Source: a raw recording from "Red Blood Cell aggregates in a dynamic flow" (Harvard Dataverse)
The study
The authors develop automatic detection of red blood cell aggregates in flow. Human red cells in their own plasma are sheared by a co-flowing stream in a microchannel. The collection covers two samples (#6 at 23 °C, #11 at 37 °C, so sample and temperature are confounded), three hematocrits and five flow rates, one recording each.

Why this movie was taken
It is the 10% hematocrit, 35 µL/hr condition for sample #6 at 23 °C (highest flow rate; listed shear rate 27.6/s). Transmitted light, 20X, cropped to the blood layer; entraining fluid above and wall below are inferred. Only the processed video exists. Tints are not stains or identities: they code detected size in each frame, blue small, green medium, red large (order inferred, limits unknown). Black circles appear to mark centroids. Touching or overlapping cells can be tinted as one object, so a colour change need not mean binding or break-up. About 0.54 µm/pixel (inferred). 60 frames, 0.125 s apart, 0 to 7.4 s, subsampled from 160 frames/s; cells move more than their diameter between frames, so individuals may not be trackable. Flow is inferred right to left. Motionless specks are probably dirt. No stimulus is recorded; time since flow onset is unknown.

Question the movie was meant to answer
What sizes of cells and aggregates are detected at this hematocrit and flow rate, and how are they distributed in the layer over time?

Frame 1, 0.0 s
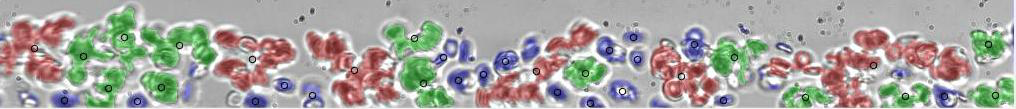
Human red cells suspended in their own plasma are moving as a thin layer along the channel wall, dragged by the faster stream beside them. Each cell is a flexible, haemoglobin-filled disc with no nucleus. From other work, plasma proteins, chiefly fibrinogen, draw red cells together reversibly, either by bridging membranes or by depletion from the gap between them, while the negatively charged glycocalyx opposes contact. At rest this favours face-to-face stacks, or rouleaux; shear brings cells into collision but also peels them apart, so aggregate size reflects a balance. Here that balance is probed at the collection's highest flow rate, listed as 27.6/s, with a dilute 10% hematocrit.

The layer is already a mixture: the detector finds large, medium and small objects side by side. Large, lobed groups several cells across are separated by plasma gaps holding lone, often oval cells, probably discs seen tilted. Small objects are frequent near the wall but also occur higher up, and the layer's edge toward the entraining fluid is uneven. Shear has therefore not dispersed the cells evenly, and clustering probably persists. However, some large objects may be merely touching or overlapping cells, and one frame cannot show whether they are bound.

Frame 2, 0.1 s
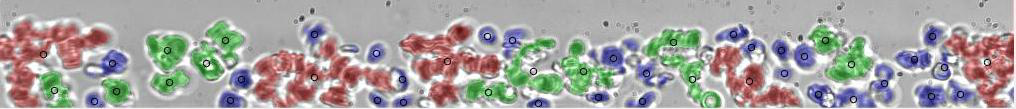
Flow has carried the cells and groups downstream. The place where smaller groups and lone cells lay beside each other now holds a large multi-cell group, which is passage of blood past the camera, not evidence that those cells joined. Cells beside the entraining stream advance roughly 60 µm per frame and those near the wall 25 to 30 µm, so the visible layer shears at about 6/s on average. The listed 27.6/s is probably the steeper mid-depth value, the plane used in the authors' related study (PMC6053157). At the average rate a freely rotating group would turn only about 20° between frames, but one at mid-depth could turn nearer a quarter revolution, so shape changes alone cannot show break-up.

The mixture itself persists: several large groups spanning much of the layer are again separated by plasma gaps and lone cells. In one large group the cells lie closely packed with plasma gaps inside, as expected of a loose clump, although overlap could look the same. Small objects appear somewhat more numerous, but one frame cannot establish a shift toward dispersal. Probably adhesion still holds some clusters together against shear.

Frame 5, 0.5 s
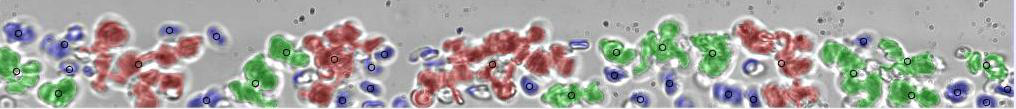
The suspension stays heterogeneous: shear has neither dispersed the cells nor gathered them into one network. Over the interval, mostly medium groups give way to several long, branching large ones, then to a more mixed population. Fresh blood alone cannot produce a swing this quick. The area in large groups nearly doubles between 0.25 and 0.4 s, while total detected cell area changes by only about 6% and roughly a tenth of the view is replaced. Much the same cells are therefore being regrouped, through narrow contacts that form and open or through overlap at different depths. The slight rise in small objects noted at 0.1 s was not a trend.

The largest groups are open and irregular, with cells joined through narrow contacts around pockets of plasma. If those contacts are adhesive, they are probably where shear would peel a group apart; some may be only overlap. Fine parallel banding inside some passing groups suggests discs stacked face to face, as in short rouleaux. Now a wide plasma gap separates two clumps, while a lone cell near the entraining stream lies edge-on, its long axis along the flow.

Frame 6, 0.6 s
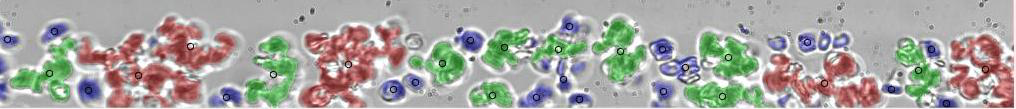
The blood still carries clusters of very different sizes past the camera, with no net shift toward dispersal or growth. Large, open groups now flank a stretch of medium groups and lone cells, although the area in large groups has hardly changed since 0.5 s. One large group encloses plasma pockets, and its centroid falls on one of them, so its cells share only part of their membrane area with neighbours. Next to the entraining stream, several oval cells ride in a loose row with plasma between them, probably tilted discs not bound to each other. Some stand across the flow, unlike the edge-on cell aligned with it at 0.5 s. In other work, red cells in plasma tumble or roll at comparable shear rates, which could give this mix of orientations, though these are different cells and no turning is seen. Nor can break-up be inferred: two adjoining large clumps marked as separate objects could be parting, meeting or merely passing at different depths.

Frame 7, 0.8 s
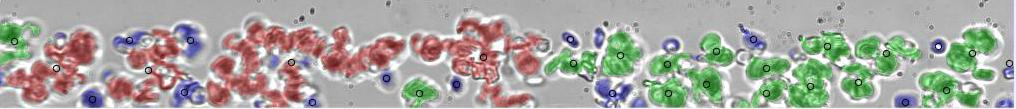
The passing blood now holds two packing states side by side: long, branching networks in the downstream half, and more compact, medium clumps separated by narrow plasma gaps upstream. Both are under the same imposed flow, so the contrast again probably reflects local crowding and collision history rather than a change in adhesion.

The clumps' close spacing suggests how the networks could be built. A few extra contacts, adhesive or merely overlapping, would join several clumps into one large object. One downstream network arches around plasma and a small detected object, with a long arm reaching toward its neighbour. Cells at its two heights should be carried at different speeds, so the structure must rotate, deform or lose contacts; which of these follows cannot be seen.

A pale, rounded profile, probably a lone cell, lies untinted beside one clump, so the small class probably undercounts dispersed cells.

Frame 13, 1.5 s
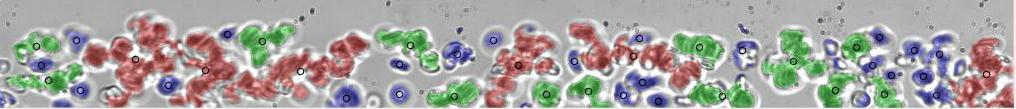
The red cells keep the same broad mix of clusters and free cells. Runs of medium groups, long networks and scattered cells alternate within fractions of a second: at 1.1 s the area in large groups doubles in one frame while total cell area hardly changes, so existing clumps are being linked, by contact or overlap, and unlinked again. A chain of large clumps now spans much of the downstream layer, while lone cells and medium groups dominate most of the upstream part.

Fine, evenly spaced banding recurs in several passing medium groups, including one now near the entraining stream. Chance overlap would rarely align discs so regularly, so these are probably short rouleaux. That strengthens the case for adhesion, though not for every joint in the networks, and contact area alone need not set strength: pulled pairs of red cells in plasma can resist more as their contact shrinks (PMC9763627).

Lone cells differ in sharpness, some showing a pale centre and others blurred, probably because they lie at different depths and tilts. The authors' related study used a 60 µm deep channel and saw aggregates overlap in different planes (PMC6053157), so overlap probably enlarges some apparent clusters. The free cells are a pool that could join clusters or be shed from them, but no exchange can be followed here.

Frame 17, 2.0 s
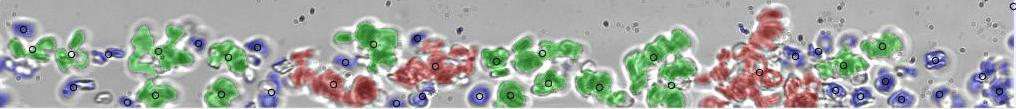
Shear is carrying one clump over a larger group until the two look joined. A compact medium clump near the entraining stream rides above a network at 1.8 and 1.9 s, and now projects from the top of a large group, having advanced 55 to 58 µm per frame. The clump could have slid slightly ahead over slower cells beneath until they touched, which is how shear builds aggregates. But its speed has not dropped on meeting the group, so a light touch, or overlap at another depth, fits equally well.

Close to the wall, a medium clump can probably be followed from 1.6 s without breaking up, which suggests its cells adhere. It advances about half as far per frame as the upper clump, as cells near the wall generally do. Shear averaged over the visible layer is therefore only about 6/s, well below the listed 27.6/s, though cells at mid-depth may experience more.

Overall, networks still alternate with medium clumps and free cells.

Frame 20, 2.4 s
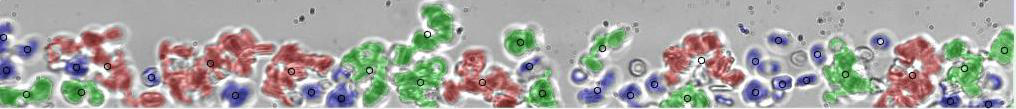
The clump that met the large group at 2.0 s is separate again, so any joint was brief. The clump stands on the group at 2.0 and 2.1 s, first trailing its base and then nearly upright. By 2.3 s it is a separate object with plasma beneath it, and another equal step places it in the current view. Cells nearer the entraining stream outrunning those below would swing the clump over until a few contacts gave way. Yet it advances 58 to 60 µm per frame while joined and after parting, so the group exerted no measurable drag. The contact was weak or only projected overlap. The clump's own banded cells stay together at 2.3 s, which is better evidence of adhesion than the joint at its base.

The clump now seems to touch a neighbour just below, while the group beneath appears as several objects, although its break-up is less certain. Contacts, or overlaps, are lost and remade as networks and free cells continue to pass.

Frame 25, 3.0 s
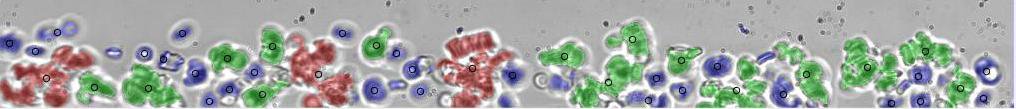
The same riding clump appears to go through a second round of contact and release. The clump that seemed to touch a neighbour at 2.4 s sits over a large network at 2.5 s, hangs on by a narrow neck at 2.6 s, and is a separate object with plasma beneath it at 2.8 s, before leaving the view. A thin neck that then parts is what a small adhesive contact would show under pulling. But the clump keeps moving 56 to 64 µm per frame throughout, so the link is weak at most, and projected overlap remains possible. The clump's own banded cells stay together, so face-to-face stacking again seems to outlast side contacts.

A short rouleau of about five discs, lying along the flow atop a large group at 3.0 s, shows such stacking clearly. Beyond it, the upstream blood carries medium clumps and free cells but no large group. The layer is also becoming sparser: detected cell area is about 18% below its level at 0.0 s, and the area in large groups is less than half as great. Fewer crowded cells would make fewer contacts and fewer overlaps, so part of this loss of large groups is probably dilution of the passing blood.

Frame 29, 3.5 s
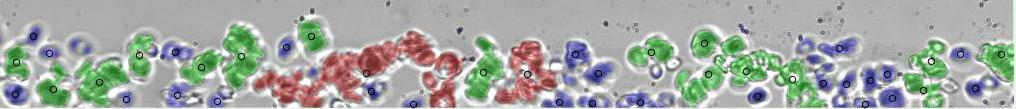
Medium clumps are being linked into large networks within the view. Two big groups appear by 3.1 s in the upstream half, which held none at 3.0 s, and both lie too far from the entry edge to have arrived in one frame. They therefore occupy blood that held medium clumps, now joined by new contacts or by overlap. Branching groups dominate the downstream half at 3.3 s, and smaller pieces follow at 3.4 s. I cannot match groups between these frames confidently, so adhesive assembly and break-up are not shown.

A large group now arches over plasma and free cells for roughly 0.1 mm, more than ten cell diameters. Its crown is nearer the faster stream than its feet, so shear should be stretching or tilting it and loading its narrowest contacts.

Farther upstream, many cells sit close together near the wall yet remain separate objects. Proximity alone therefore does not join cells; contact time, orientation and adhesion probably matter too. Some small objects at 3.1 s and now look square, probably short stacks seen from the side, so the small class likely includes tiny rouleaux as well as single cells.

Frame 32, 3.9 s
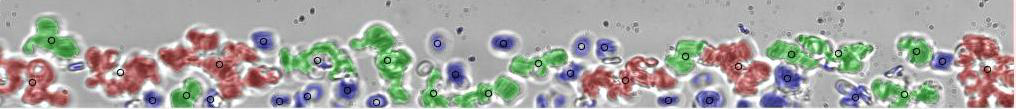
The red cells regroup from mostly medium clumps with many free cells into more numerous large groups. The detector finds two large groups at 3.5 s, three at 3.6 and 3.8 s, and about six now. The area in large groups rises by four fifths over this interval while total detected cell area rises only about 3%, so existing clumps have mostly been linked, by contact or by overlap at different depths, rather than replaced by denser blood. Only the group at the upstream end is close enough to the entry edge to have just arrived. I cannot match the groups confidently between frames, and the individual networks are not longer: none now approaches the roughly 0.1 mm arch of 3.5 s, whose fate is unknown.

In one large downstream group, cells with fine parallel banding sit beside a narrow plasma pocket, suggesting that short rouleaux have joined side to end. From other work, such branching is how rouleaux form networks, and it may leave small, more vulnerable joints between firmer stacks.

Between the large groups, well-spaced free cells line the edge toward the entraining stream, while others lie near the wall. Single cells thus persist at both heights, alongside clusters under the same imposed flow.

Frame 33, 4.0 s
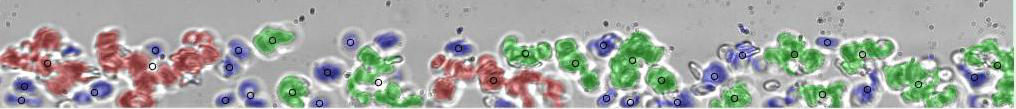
The red cells are now detected as fewer large groups, three instead of about six, with medium clumps and free cells filling most of the upstream half. Fresh blood alone cannot explain this. Flow replaces only about a tenth of the view per frame at the crown and a twentieth near the wall, and the total detected cell area is unchanged while the area in large groups falls by about 30%.

Two large groups near the downstream end could have left, and a peaked group behind them probably moved into their place with its outline roughly kept. Elsewhere, narrow contacts may have opened or closed as shear turned the groups, moving them across the detector's size limit. Opening of gaps in projection would do the same without break-up. The compact clumps themselves persist, as expected if joints between them are weaker than contacts within them.

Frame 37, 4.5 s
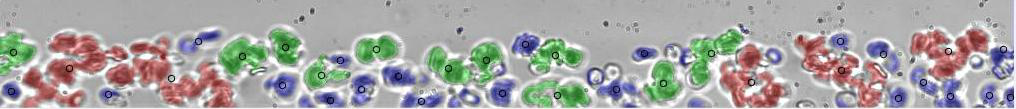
The red cells pass through a stretch of mostly medium clumps and free cells, then return to larger networks, so neither state lasts. Large groups fall to one at 4.3 s, with the area in large groups lower than at any earlier time, and rise to five now, although total detected cell area changes by less than a tenth. Over this half second about 40% of the view has been replaced at the crown but only about 20% near the wall, so much of the change is regrouping of the same blood. The large group nearest the upstream end has only just entered, so it probably formed before arriving. Two others now occupy blood that held mainly medium clumps at 4.4 s; a few new contacts, or overlaps, could have linked such clumps.

The one group that stays large is V-shaped at 4.1 s, with a plasma notch between its arms. At 4.3 s a flatter group lies one step downstream, and the upstream arm is probably the separate compact clump above it. If so, shear opened a joint while the clump itself held.

Two ring-like cells near the wall, probably discs face-on, remain untinted, so free cells are still undercounted.

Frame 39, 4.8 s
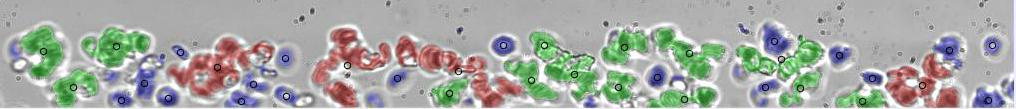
Shear is probably bringing neighbouring red cell clumps into contact, though none of the resulting joints is proved to last. Two medium clumps lie almost touching in the middle of the layer at 4.5 s. About 70 µm downstream at 4.6 s, a single large group holds their place, but it covers some 60% more area than the pair, so other cells have also joined or overlap it. A similar large group lies about 55 to 60 µm further on now and is probably the same one. Farther downstream, another medium pair becomes a large group of closely matching area by 4.6 s; it then nears the exit and its fate is unclear. Slight speed differences could close such narrow plasma gaps, letting adhesion act, though overlap in projection would look the same.

A two-lobed clump between these pairs stays separate at 4.6 s. By 4.8 s the object in its expected place covers about twice the area, so it too may have merged or been overlapped. Meanwhile the upstream blood holds mainly medium clumps, and large groups number four, so these unions bring no net growth.

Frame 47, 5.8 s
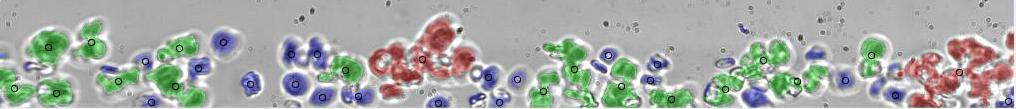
Shear is probably turning large red cell groups and opening some of their joints. At 5.1 s one group leans upstream with its top trailing; steps of about 30 to 40 µm bring it to an irregular form at 5.3 s and nearly upright at 5.4 s, when four large groups are in view. The faster stream beside its crown should turn it this way. At 5.5 s no object anywhere in the view is large, although total detected cell area has changed by only about 2%. Two medium clumps lie about where the turning group should be, with nearly its combined area, so it has probably parted at a joint, or a gap opened in projection. All four large groups disappearing at once shows how few narrow links, or overlaps, separate the large class from the medium one. A two-lobed large group at 5.6 s may include part of the same cells, but its identity is insecure.

Other joints are brief too: the sloping chain of 4.8 s is probably the row of separate clumps at 4.9 s. Two parallel banded stacks at 5.3 s, probably short rouleaux, lie within one group.

Two large groups are again in view now, one just entering. Detected cell area is more than a quarter below its level at 0.0 s, so the passing layer is still becoming sparser while its clumps link and part.

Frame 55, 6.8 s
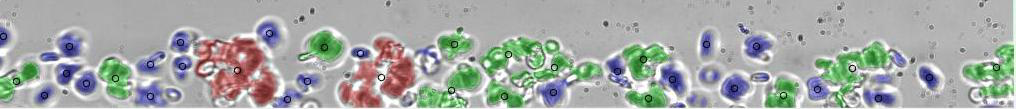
Red cell clumps probably link into larger networks and part again within a few tenths of a second. At 6.1 s two medium clumps, one finely banded, ride side by side near the entraining stream. By 6.3 s a compact large group, banded along its top, lies about 80 µm downstream, and similar steps lead to a ragged large group at 6.4 s and a broad network about 80 µm long at 6.5 s. The detected area rises by about 70% in that last step, so if the matches hold, further clumps have joined or overlap it.

At 6.5 s five large groups are in view; at 6.6 s only one remains, though total cell area falls just 4%. That survivor has its crown ahead and a narrow tail trailing toward the wall, the shape that faster plasma above and slower plasma below would give a loose cluster. It lies only about 55 µm beyond the broad network, a shorter step than before, so whether they are the same cells, and whether adhesion held them together, is unclear.

Another pair of upright medium clumps at 6.6 s probably becomes the more downstream large group now. Two large groups are in view, among many medium clumps and free cells, and the layer remains sparser than at the start.

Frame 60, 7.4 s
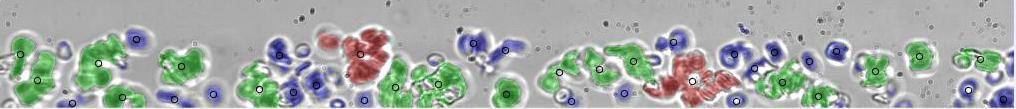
Shear is probably still opening red cell groups while free cells and clumps persist. At 7.0 s two large groups follow one another in the upstream part: a long arch with a trailing compact one. By 7.1 s, a similar step downstream with matching free cells behind them, the arch is probably the two adjoining medium clumps, and the compact group a sloping chain whose top leads toward the exit. Faster plasma near the entraining stream would tilt the chain this way and pull on the arch's narrow contacts, though a gap opening in projection could also split the arch. I cannot follow their later fate securely.

A crown of parallel-edged discs tops another large group at 7.1 s, probably a short rouleau among looser side contacts. Large groups go from two to three, fall to one, then return to two, with free cells and medium clumps throughout.

Over the recording, quick regrouping is superimposed on a steady loss. From the first to the last 1.25 s, detected cell area falls by about a fifth and the area in large groups by more than half, while medium clumps hold level and small objects gain only slightly. The layer also becomes thinner. Fewer cells at lower crowding should collide and overlap less often, so dilution probably contributes; shear breaking the clusters may add to it, but cannot be separated here.

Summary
Human red cells in plasma form weak, reversible clusters. From other work, plasma proteins such as fibrinogen favour contact, while the charged glycocalyx opposes it. Shear both brings cells together and pulls them apart. From 0.0 s the flowing layer already held free cells, compact clumps and open networks, so assembly from dispersed cells was not seen. A network at 0.8 s and an arch at 3.5 s each reached about 0.1 mm.

Two changes run together. On a scale of tenths of a second, large groups come and go: six at 3.9 s, one at 4.3 s, none at 5.5 s, five at 6.5 s. Total cell area barely changes from frame to frame, so these swings are mostly clumps linking and parting, or overlapping, rather than fresh blood arriving. A riding clump seemed to meet and leave larger groups between 1.8 and 2.8 s, yet kept moving about 60 µm per frame, so its links were weak or only projected.

More slowly, the layer becomes thinner and sparser. From the first to the last 1.25 s, detected cell area falls by about a fifth and the area in large groups by more than half. Lower crowding probably contributes by reducing collisions and overlaps; slow dispersal by shear cannot be excluded.

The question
The movie answers this partly. At 10% hematocrit and 35 µL/hr, small, medium and large objects usually coexist, although no large one is detected at 5.5 s. Large groups often span much of the layer's height (0.0, 0.8 and 4.5 s) and average about four per frame at first, two to three at the end. Medium clumps lie between and beside them and keep a nearly constant area. Small objects occur both near the wall and toward the entraining stream (0.0, 3.0 and 7.4 s). Mean detected object area falls by about a quarter.

True aggregate size remains unclear: class limits are unknown, some free cells are undetected (4.5 s), small objects may include short rouleaux, and clusters in different planes can overlap, as the authors' related study reports for a 60 µm deep channel (PMC6053157). One recording cannot show effects of flow, hematocrit or temperature, nor why the layer thins.

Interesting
1. Face-to-face stacks seem to outlast side contacts. The riding clump kept its banded cells together while its narrow neck parted (2.3 to 2.8 s), and a short rouleau stands out at 3.0 s. Networks may therefore be stacks joined by weak links. Contact area alone may not explain this, because pulled pairs in plasma can resist more as their contact shrinks (PMC9763627). Confidence is low to moderate; track contacts at the original 160 frames/s and measure peeling forces by contact geometry with optical tweezers.

2. Most visible cells experience less shear than the listed 27.6/s. Cells advance 25 to 30 µm per frame near the wall and about 60 µm at the crown, roughly 6/s on average. The listed value is probably a mid-depth slope, and slower cells at other depths share the same projection. Gentler shear there could help clusters survive. Confidence is moderate; map velocity by height and depth with particle tracking.

3. Many cells stayed free, even beside neighbours (3.5 s). Brief contact, poor orientation or different depths may suffice to explain this, but cells may also differ in adhesiveness, perhaps with age. Confidence is low; compare density-separated cells in the same plasma, with non-aggregating buffer as a control for overlap.

